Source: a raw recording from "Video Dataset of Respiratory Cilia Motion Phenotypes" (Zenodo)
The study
The authors filmed pieces of mouse trachea with a high-speed camera under different temperatures, drugs and ACE2 manipulations, to build a benchmark set for computer analysis of airway cilia motion.

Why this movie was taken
It is one of 14 control fields, apparently from two preparations (inferred from file names; number of mice unknown), collected as a reference for the treated samples and not chosen for a particular event. It shows a live BALB/c tracheal explant in L-15 medium with 10% FBS, imaged within 2 days of collection at 22 C, with the ciliated edge meant to be seen from the side. Grey is label-free transmitted light (DIC), one focal plane; there is no fluorescent marker. The field is 64 µm wide (0.0998 µm per pixel). There are 125 frames, 8 ms apart, from 0 to 0.992 s, based on the stated 250 frames/s; each averages two raw frames, which can blur fast motion. No stimulus is recorded during the clip. Camera column stripes were subtracted, and there was no registration. The recording is dim, so the contrast stretch amplifies noise. Small motionless dark specks are probably dust in the optics. The direction of the larynx is unknown.

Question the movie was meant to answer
What motion, if any, is visible along the tissue edge in untreated trachea at room temperature, where is it, and is it periodic?

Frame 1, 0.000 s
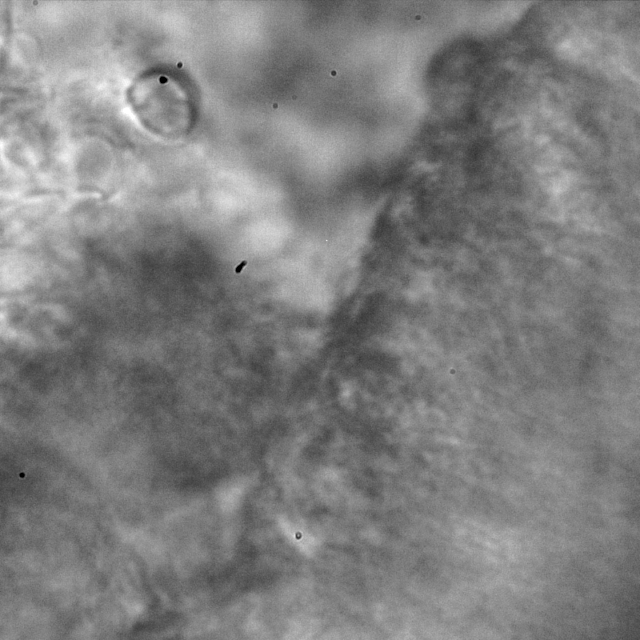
The tissue is the lining of a mouse trachea, a sheet in which multiciliated cells sit among secretory cells, with basal cells beneath. Each multiciliated cell carries a few hundred motile cilia, about 5 µm long in mouse. Inside each cilium, ATP-driven dynein arms slide neighbouring microtubule doublets, and the axoneme's links turn that sliding into bending. A fast effective stroke and a bent recovery stroke push fluid and mucus along the airway. In other work, mouse tracheal cilia at room temperature usually beat at several to over ten cycles per second, slower than at body temperature, so this one-second control clip should cover several beats if the cilia are active.

Here the tissue slopes down toward a medium-filled cleft, and its border is dark and fuzzy with faint fine streaks. That fits a ciliary fringe seen obliquely, but no single cilium is resolved, and out-of-focus tissue could look similar. A rounded bulge on the upper border is probably a swollen or protruding cell. Across the cleft lies a rounded body about 7 µm wide, perhaps a shed epithelial cell or a blood cell. One still cannot show whether the cilia are beating; that needs repeated, local change along this border.

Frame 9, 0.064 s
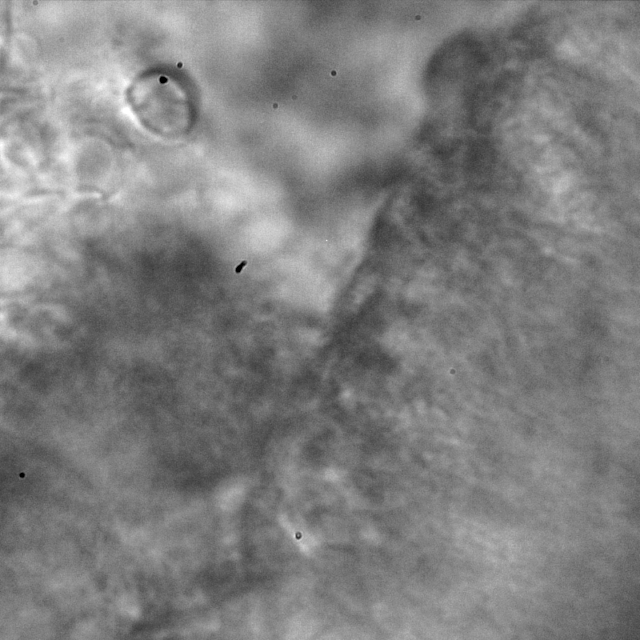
The cilia along the sloping border are very probably beating. Fine streaks there rearrange within tens of milliseconds, while the rounded body across the cleft holds its place, so neither drift of the whole explant nor a shift in focus explains it. This strengthens the reading of the border as a ciliary fringe. Low on the slope, a pale streak roughly 4 to 5 µm long, about a cilium's length, becomes distinct by 0.024 s, stays strong to 0.056 s, then weakens by 0.064 s. A bundle of neighbouring cilia swinging together, as dynein sliding bends their axonemes, would produce this.

Higher up, the texture below the bulge also reshuffles, and the bulge's outline shifts slightly; adjacent cilia may be tugging it or sweeping across it. Single cilia remain unresolved, so effective and recovery strokes cannot be told apart. In 64 ms no pattern clearly returns, so the motion is not yet shown to be periodic.

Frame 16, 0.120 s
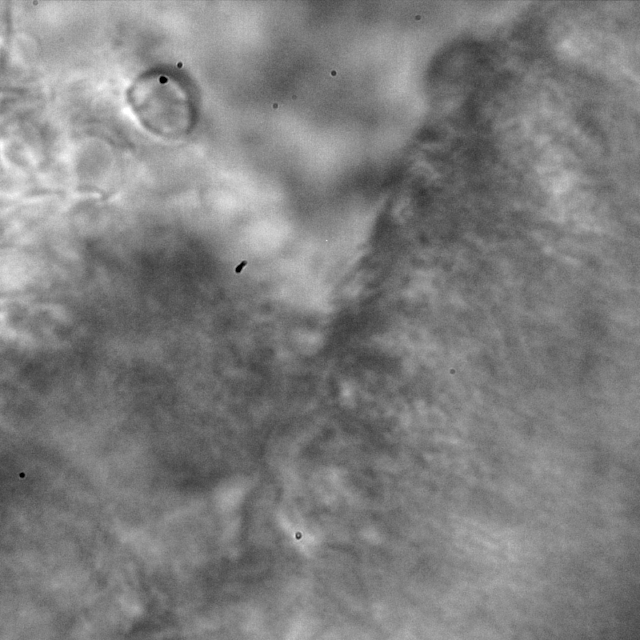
The cilia along the slope seem to move into a different part of their stroke: a compact border becomes a frayed one. At 0.064 to 0.072 s the fringe edge facing the cleft is fairly smooth, with a pale patch still visible low on the slope. That patch fades by 0.080 to 0.096 s. From 0.104 s, fine oblique streaks a few micrometres long separate along the edge, and by 0.120 s some reach slightly into the medium. Bundles of cilia spreading apart, or swinging into the focal plane as dynein bends them, would do this.

Below the bulge, new pale streaks become clear at 0.112 to 0.120 s, so more than one patch of the fringe is active, while the body across the cleft stays still. Brightness returns near the faded patch at about 0.112 s, perhaps the next beat, but its texture differs. One incomplete return does not establish a period, and stroke direction remains unreadable.

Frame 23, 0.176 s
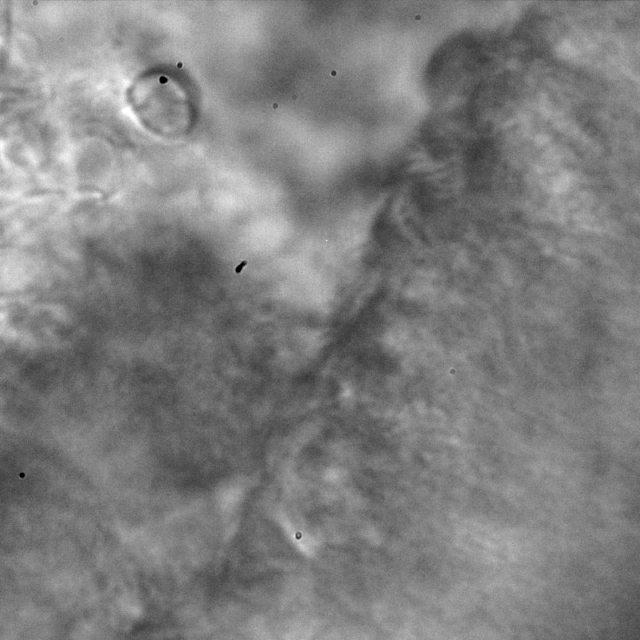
The cilia keep changing posture along the slope, and groups of them now seem to line up. The spread streaks on the lower slope persist at 0.128 s, then break into short tufts at 0.136 s and merge into a more compact edge by 0.144 s. From 0.160 to 0.176 s, longer streaks lie nearly parallel to the border. Neighbouring cilia bending over together, as dynein activity switches along their axonemes, would probably do this.

Below the bulge, pale streaks weaken at about 0.144 s, then return as a sharper, curved fan by 0.168 to 0.176 s. Texture also shifts where the border continues below the cleft, so active cilia may extend there, while the rounded body across the cleft stays put.

Two patches have now gone from streaked to smoother and back in roughly 50 ms, which hints at repeated beating. The streaks return in a different arrangement, however, so I would not yet give a frequency or stroke direction.

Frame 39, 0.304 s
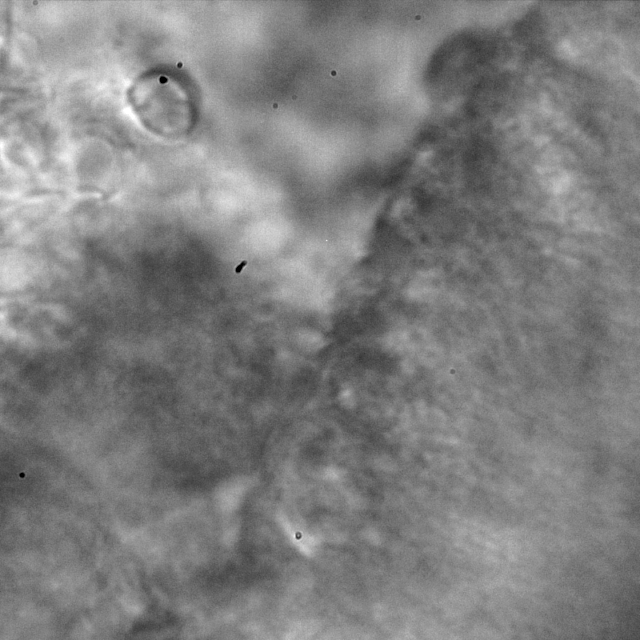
The bulge is swinging rhythmically, while the cilia along the slope pass through another, less orderly round of posture change. The bulge's outer edge stands farthest out at about 0.05, 0.18 and 0.30 s, dipping back by 0.3 to 0.4 µm in between, so it repeats about every 0.13 s. Beating cilia on or beside it are probably moving this cell, though cilia passing over it could look similar.

On the lower slope, the bundles lying along the border at 0.176 s splay by 0.200 to 0.216 s, some angled toward the medium, then close into a smoother fringe at 0.240 to 0.264 s and roughen again by 0.280 to 0.304 s. Below the bulge, the curved fan has faded by 0.200 s, a pale arc crosses just under the bulge at 0.232 to 0.248 s, and a bright spot stands near the medium by 0.304 s.

The two patches change at different moments, which probably means different beat phases, but no travelling wave is visible. The strongest motion belongs to the border; epithelial texture several micrometres deeper flickers weakly too.

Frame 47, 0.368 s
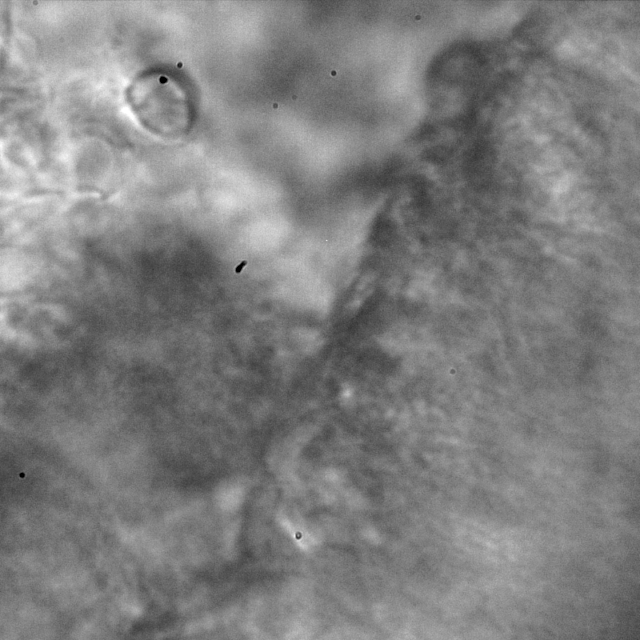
The bulge swings back toward the tissue while the cilia on the lower slope settle along the border. Between 0.304 and 0.368 s its outer edge retreats by about 0.5 µm and its interior turns paler, one half of a swing that has repeated about every 0.13 s. Cilia on the cell itself or next to it probably drive this.

The lower fringe is still rough at 0.304 to 0.312 s; by 0.328 s pale streaks run nearly parallel to the slope, and they are still there, rearranged, at 0.368 s. Cilia bent over together in a slower part of the stroke could do this, but so could successive bundles crossing the focal plane.

Just below the bulge, the pale tuft gives way to arched streaks by 0.336 to 0.360 s, which blur by 0.368 s while the lower bundles remain distinct, again suggesting that the patches are out of phase. Below the cleft, a curved pale band sharpens along the border, so movement reaches there, though it may be a cell edge being tugged. The fringe patches still show no measurable period of their own.

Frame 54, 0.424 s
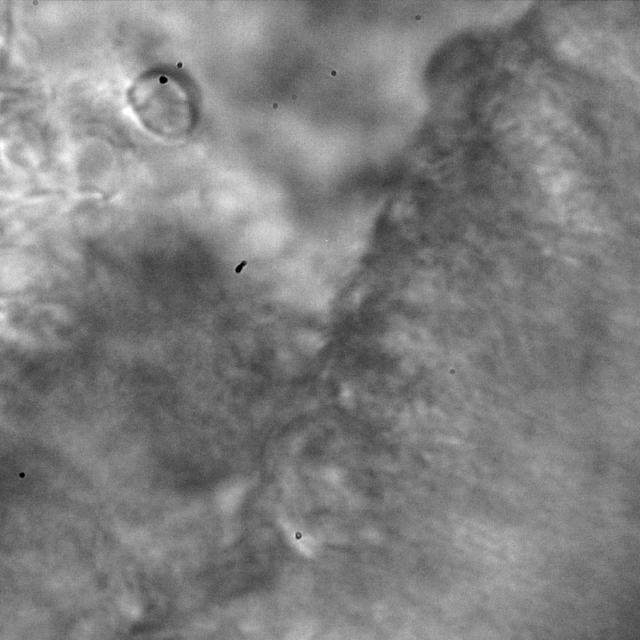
The cilia on the lower slope leave the aligned posture and the fringe frays again. Bundles lying along the border stay clear from 0.368 to 0.384 s and weaken by 0.400 s, then give way to short, oblique tufts and a ragged edge at 0.408 to 0.424 s. The cilia are probably unbending out of a shared posture as dynein activity switches sides, though bundles leaving the focal plane would look similar.

Frayed phases have now come at about 0.12, 0.21, 0.29 and 0.42 s. The gaps of 0.08 to 0.13 s show repeated motion but are too uneven, and the shapes too different, to give this patch a beat rate. The bulge is steadier: it stood farthest out near 0.05, 0.18 and 0.30 s and is moving outward again by 0.424 s, its interior darkening, which fits seven to eight swings per second.

Higher up, a pale tuft brightens from 0.408 s as the lower bundles dissolve, so patches remain offset. The curved band below the cleft fades to a thin rounded outline, perhaps a cell rocked by its neighbours.

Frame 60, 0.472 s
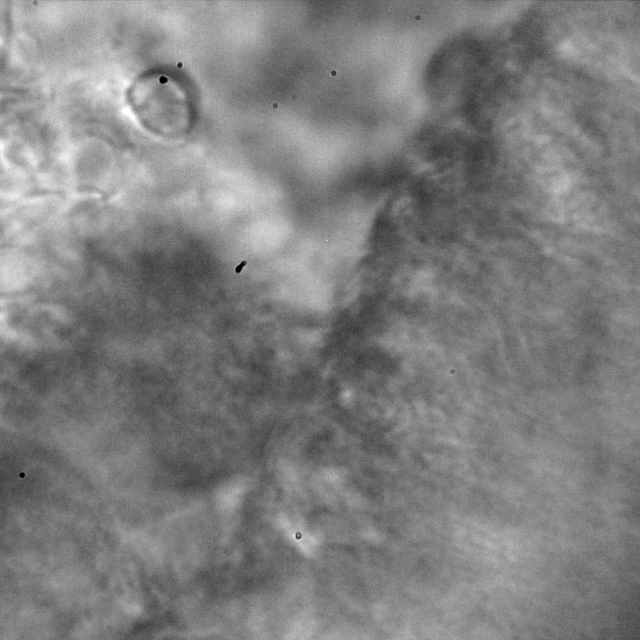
The cilia on the lower slope go back to lying along the border, then leave that posture faster than last time. The ragged tufts of 0.424 s lengthen through 0.440 s into streaks nearly parallel to the slope at 0.448 to 0.456 s; these break into short oblique tufts at 0.464 s, and by 0.472 s the edge is darker and more compact. Bundles bending together, then recovering, would probably do this.

Below the bulge, a pale fan is clearest at 0.440 to 0.448 s, then a dark patch spreads beside it from 0.456 s, with thin arched streaks remaining. A small pale ring at the top of the lower slope changes shape but keeps its place, so it may be a cell protrusion jostled by cilia.

The bulge reaches its outermost position again near 0.448 s, for the fourth time at intervals of 0.13 to 0.14 s, about seven swings per second. The lower slope is not that regular: aligned postures fall near 0.17, 0.35 and 0.45 s, and fraying returned after only about 0.04 s.

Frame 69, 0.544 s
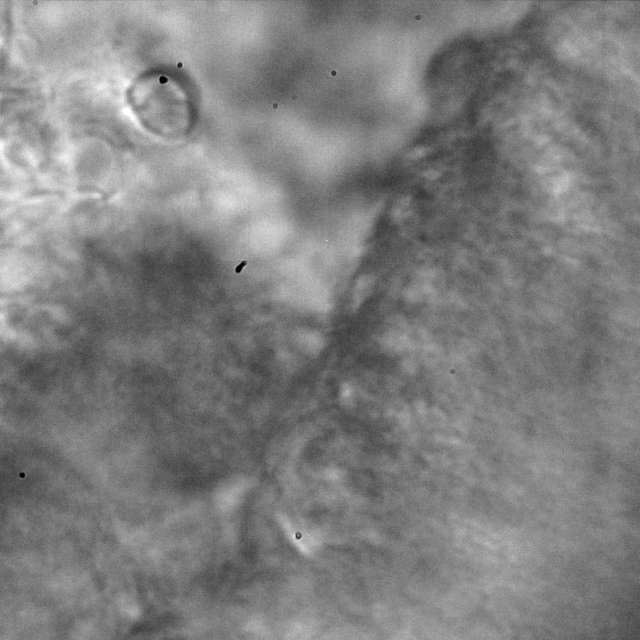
The cilia on the lower slope run through another posture change, fraying first and then folding into a smoother fringe. The dark, compact edge of 0.472 s breaks into short oblique tufts by 0.480 to 0.496 s, which lengthen into streaks along the slope by 0.512 to 0.520 s. By 0.528 to 0.544 s a thin dark line closes around a pale patch about 3 µm long. Cilia leaning over together, with a gap or pale bundle behind them, would probably give this; a similar patch behind a smooth edge was present near 0.06 s.

Below the bulge, a pale tuft flares at 0.480 to 0.488 s and a pale arc stands just under the bulge at 0.496 s; by 0.528 to 0.544 s two separate tufts remain, so this patch changes on its own schedule. The bulge is drawn in near 0.51 s and moves outward again by 0.544 s, continuing its rhythm.

The curved band below the cleft sharpens again, which fits a cell rocked by its neighbours. Texture several micrometres inside the border keeps flickering weakly but more than camera noise would make it, so cilia seen face-on or out of focus are possible there.

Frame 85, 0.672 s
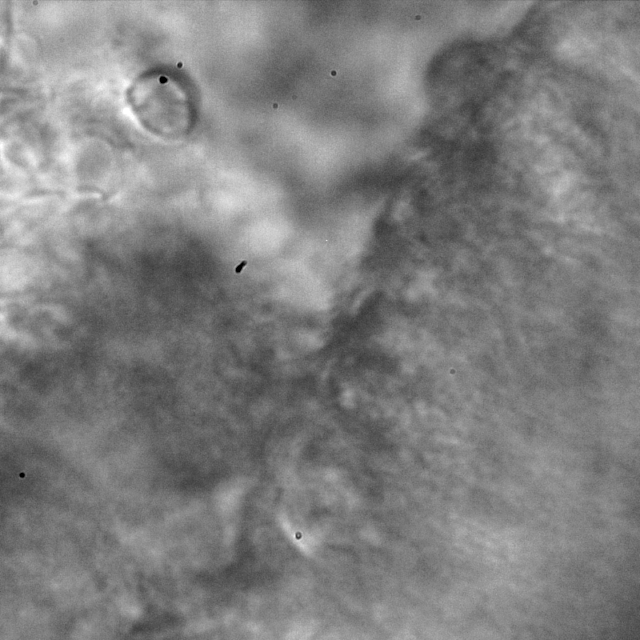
The cilia on the lower slope go through fraying, aligning and fraying again, while the bulge completes another regular swing. The smooth edge of 0.544 s breaks into short tufts by 0.568 s and splays toward the medium at 0.584 s. Bundles lie along the border near 0.608 s, then shorten into tufts at 0.632 to 0.648 s and splay again by 0.672 s. Dynein-driven bending and unbending of neighbouring cilia would probably produce this order. This return took about 0.09 s, but earlier ones took up to 0.13 s, so it does not fix a beat rate.

Below the bulge, a pale rounded tuft at 0.568 s becomes a spot near the medium at 0.584 s. Dark streaks fan out there at 0.632 s, and a pale tuft returns at 0.648 s, narrowing to a streak at the edge by 0.672 s.

The bulge's edge is farthest out near 0.59 s and drawn in again by 0.648 s, an excursion of about 0.5 µm and the fifth outward swing at 0.13 to 0.14 s spacing. It therefore keeps a steadier rhythm than the fringe beside it.

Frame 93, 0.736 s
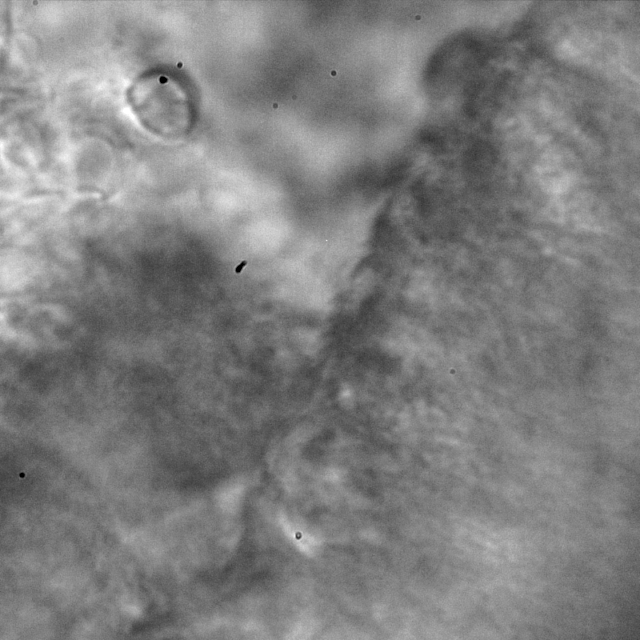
The cilia just under the bulge appear to sweep down the slope, the clearest directed movement so far. Pale bands flare just under the bulge at 0.696 to 0.704 s, and the bright material then shifts down the border by about 4 µm, ending as a fine fan on the lower part of the patch by 0.728 s. A bundle swinging over in one phase of its stroke would do this in about 0.04 s; neighbouring bundles brightening in turn could look alike, and a single pass does not show a travelling wave.

On the lower slope, the splayed bundles of 0.672 s swing toward the border and form streaks along it by 0.696 s. The edge darkens and tightens by 0.704 to 0.712 s, and by 0.728 to 0.736 s a pale patch reappears behind a thin dark rim, much as at 0.544 s. Shared bending of neighbouring cilia remains the likely cause, but the interval between these two postures, about 0.19 s, does not say how many beats it contains.

The bulge is farthest out again near 0.73 s, still on its 0.14 s rhythm. Below the cleft, the curved band sharpens from 0.704 s, again as if beating cilia rock a cell.

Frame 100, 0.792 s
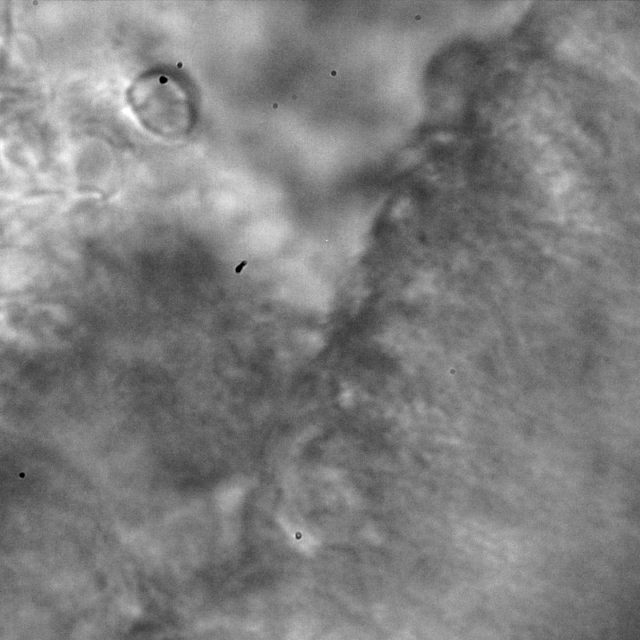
The cilia under the bulge appear to swing back the way they came. After the downward sweep ending near 0.73 s, pale material moves up the patch toward the bulge from 0.744 s and gathers into bright arched bands just under it by 0.784 to 0.792 s. This return covers about 2 to 3 µm in roughly 0.06 s, slower than the downward pass. If one bundle is swinging to and fro, the flare here near 0.70 s and this one are opposite halves of a beat, so the 0.09 s between them is not a full period. Different bundles entering focus remain possible.

On the lower slope, the pale patch behind its dark rim shrinks to bright spots by 0.744 to 0.752 s as the fringe opens. Oblique streaks follow at 0.768 s, run along the border by 0.784 s, and soften at 0.792 s.

The pale ring brightens in place. The bulge is drawn back toward the tissue near 0.78 s, its interior paler, half a swing after its outward position at 0.73 s. The curved band below the cleft softens, probably as beating cilia tug these cells.

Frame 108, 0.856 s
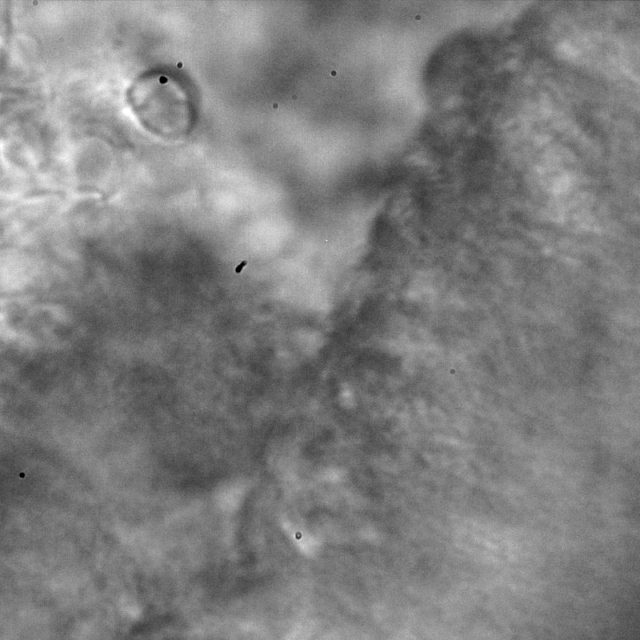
The cilia below the bulge end their upward swing and lose their common posture. The pale arched bands just under the bulge stay bright to 0.808 s and dissolve by 0.816 s; a small tuft then appears lower on the patch at 0.832 s and becomes a fine fan by 0.848 to 0.856 s. Unlike the sweep near 0.70 to 0.73 s, no bright material can be followed from one place to the other, so this may be a different bundle coming into focus rather than the same sequence repeated.

On the lower slope, bright streaks at 0.800 s soften by 0.816 s, splay toward the medium at 0.824 to 0.832 s, and lie along the border again by 0.848 s. That is only about 0.06 s after the last aligned posture, so this patch still gives no steady beat rate.

The pale ring breaks into thin streaks by 0.824 s, so my reading of it as a protrusion looks weaker; it may be a ciliary bundle. The bulge swings outward once more and its interior darkens, reaching its outermost position near 0.86 s, about 0.14 s after the previous one.

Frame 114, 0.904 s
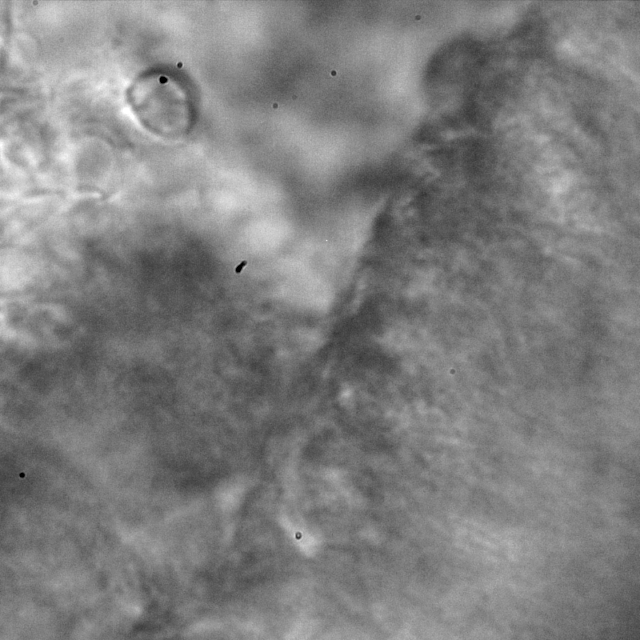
The cilia just under the bulge begin to move down the slope again, while those on the lower slope hold a folded posture. The small fan below the bulge contracts to a pale tuft by 0.864 to 0.880 s; thin arched streaks then spread from 0.888 s, and by 0.904 s one bright strand crosses a dark patch and is shifting away from the bulge. The last downward movement here was near 0.70 s and the upward one near 0.78 s, so if one bundle is responsible a full to-and-fro cycle takes about 0.2 s, or roughly five beats per second. Two similar passes are too few to call this a measured frequency.

On the lower slope, loose streaks gather by 0.864 s into a pale bundle behind a dark rim. The rim is smooth from 0.872 to 0.888 s, then the bundle splits and narrows by 0.904 s. Cilia lying over together, then starting to unbend, would probably do this. The comparable posture was near 0.74 s, about 0.13 s or more ago, and this patch remains irregular, perhaps because different bundles cross the focal plane.

The bulge moves inward from its position at 0.86 s, on schedule.

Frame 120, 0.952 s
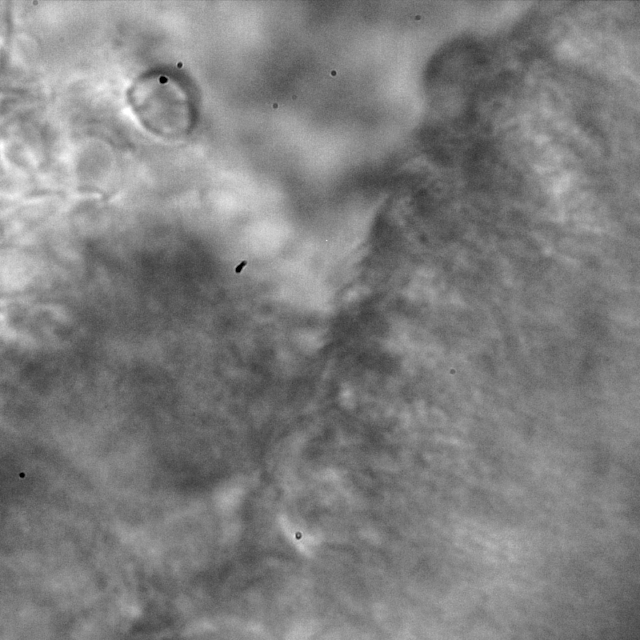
The cilia below the bulge complete a second downward sweep, much like the one near 0.70 to 0.73 s. The bright strand just under the bulge fades by 0.912 to 0.920 s as pale material gathers lower on the patch, where it loosens into fine streaks by 0.936 to 0.944 s. From 0.88 s the bright material has shifted about 5 µm along the border in roughly 0.06 s. A bundle swinging over, or adjacent bundles brightening in turn, would give this. The two sweeps are about 0.2 s apart, consistent with about five cycles per second, but which one is the effective stroke cannot be told.

On the lower slope, the bundles lie along the border from 0.912 to 0.928 s, then fray toward the medium by 0.944 s and shorten into ragged tufts by 0.952 s. Cilia unbending together would probably do this. The last splay was about 0.12 s earlier, so this patch remains irregular.

The pale ring re-forms in place by 0.920 s and loosens again, leaving both a jostled protrusion and a recurring ciliary bundle possible. The bulge is fully drawn in near 0.93 s, continuing its steady swing.

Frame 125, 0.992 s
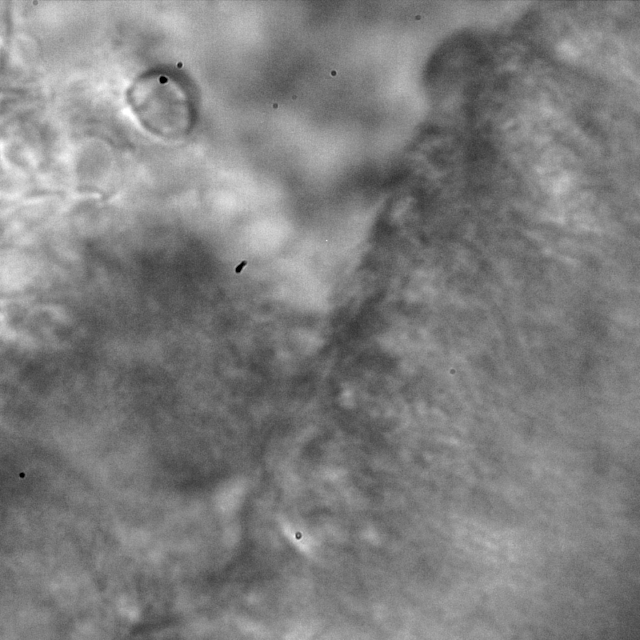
The cilia end the clip still moving: those on the lower slope fold back along the border as those under the bulge start another upward swing. On the slope, ragged tufts reach obliquely toward the medium at 0.960 s, gather beside a pale bundle at 0.968 s, and lie along a smoother edge by 0.984 to 0.992 s, probably as dynein bends neighbouring cilia together. The last aligned posture was about 0.07 s earlier, so this patch stays uneven.

Under the bulge, pale arched bands emerge at 0.976 s and move toward it by 0.992 s, as at 0.77 to 0.79 s. The flares near 0.70, 0.79, 0.90 and 0.98 s thus alternate between downward and upward passes, so their spacing of about 0.1 s is probably half a cycle and points to roughly five cycles per second. The pale ring re-forms at 0.984 s and stretches into a streak by 0.992 s, favouring a ciliary bundle over a protrusion.

The bulge nears its outermost position again, closing about seven swings at 0.13 to 0.14 s each. Over the second it is the clearest periodic movement, about seven per second; the fringe patches move repeatedly but without one sharp frequency, and stroke direction and any travelling wave remain unresolved.

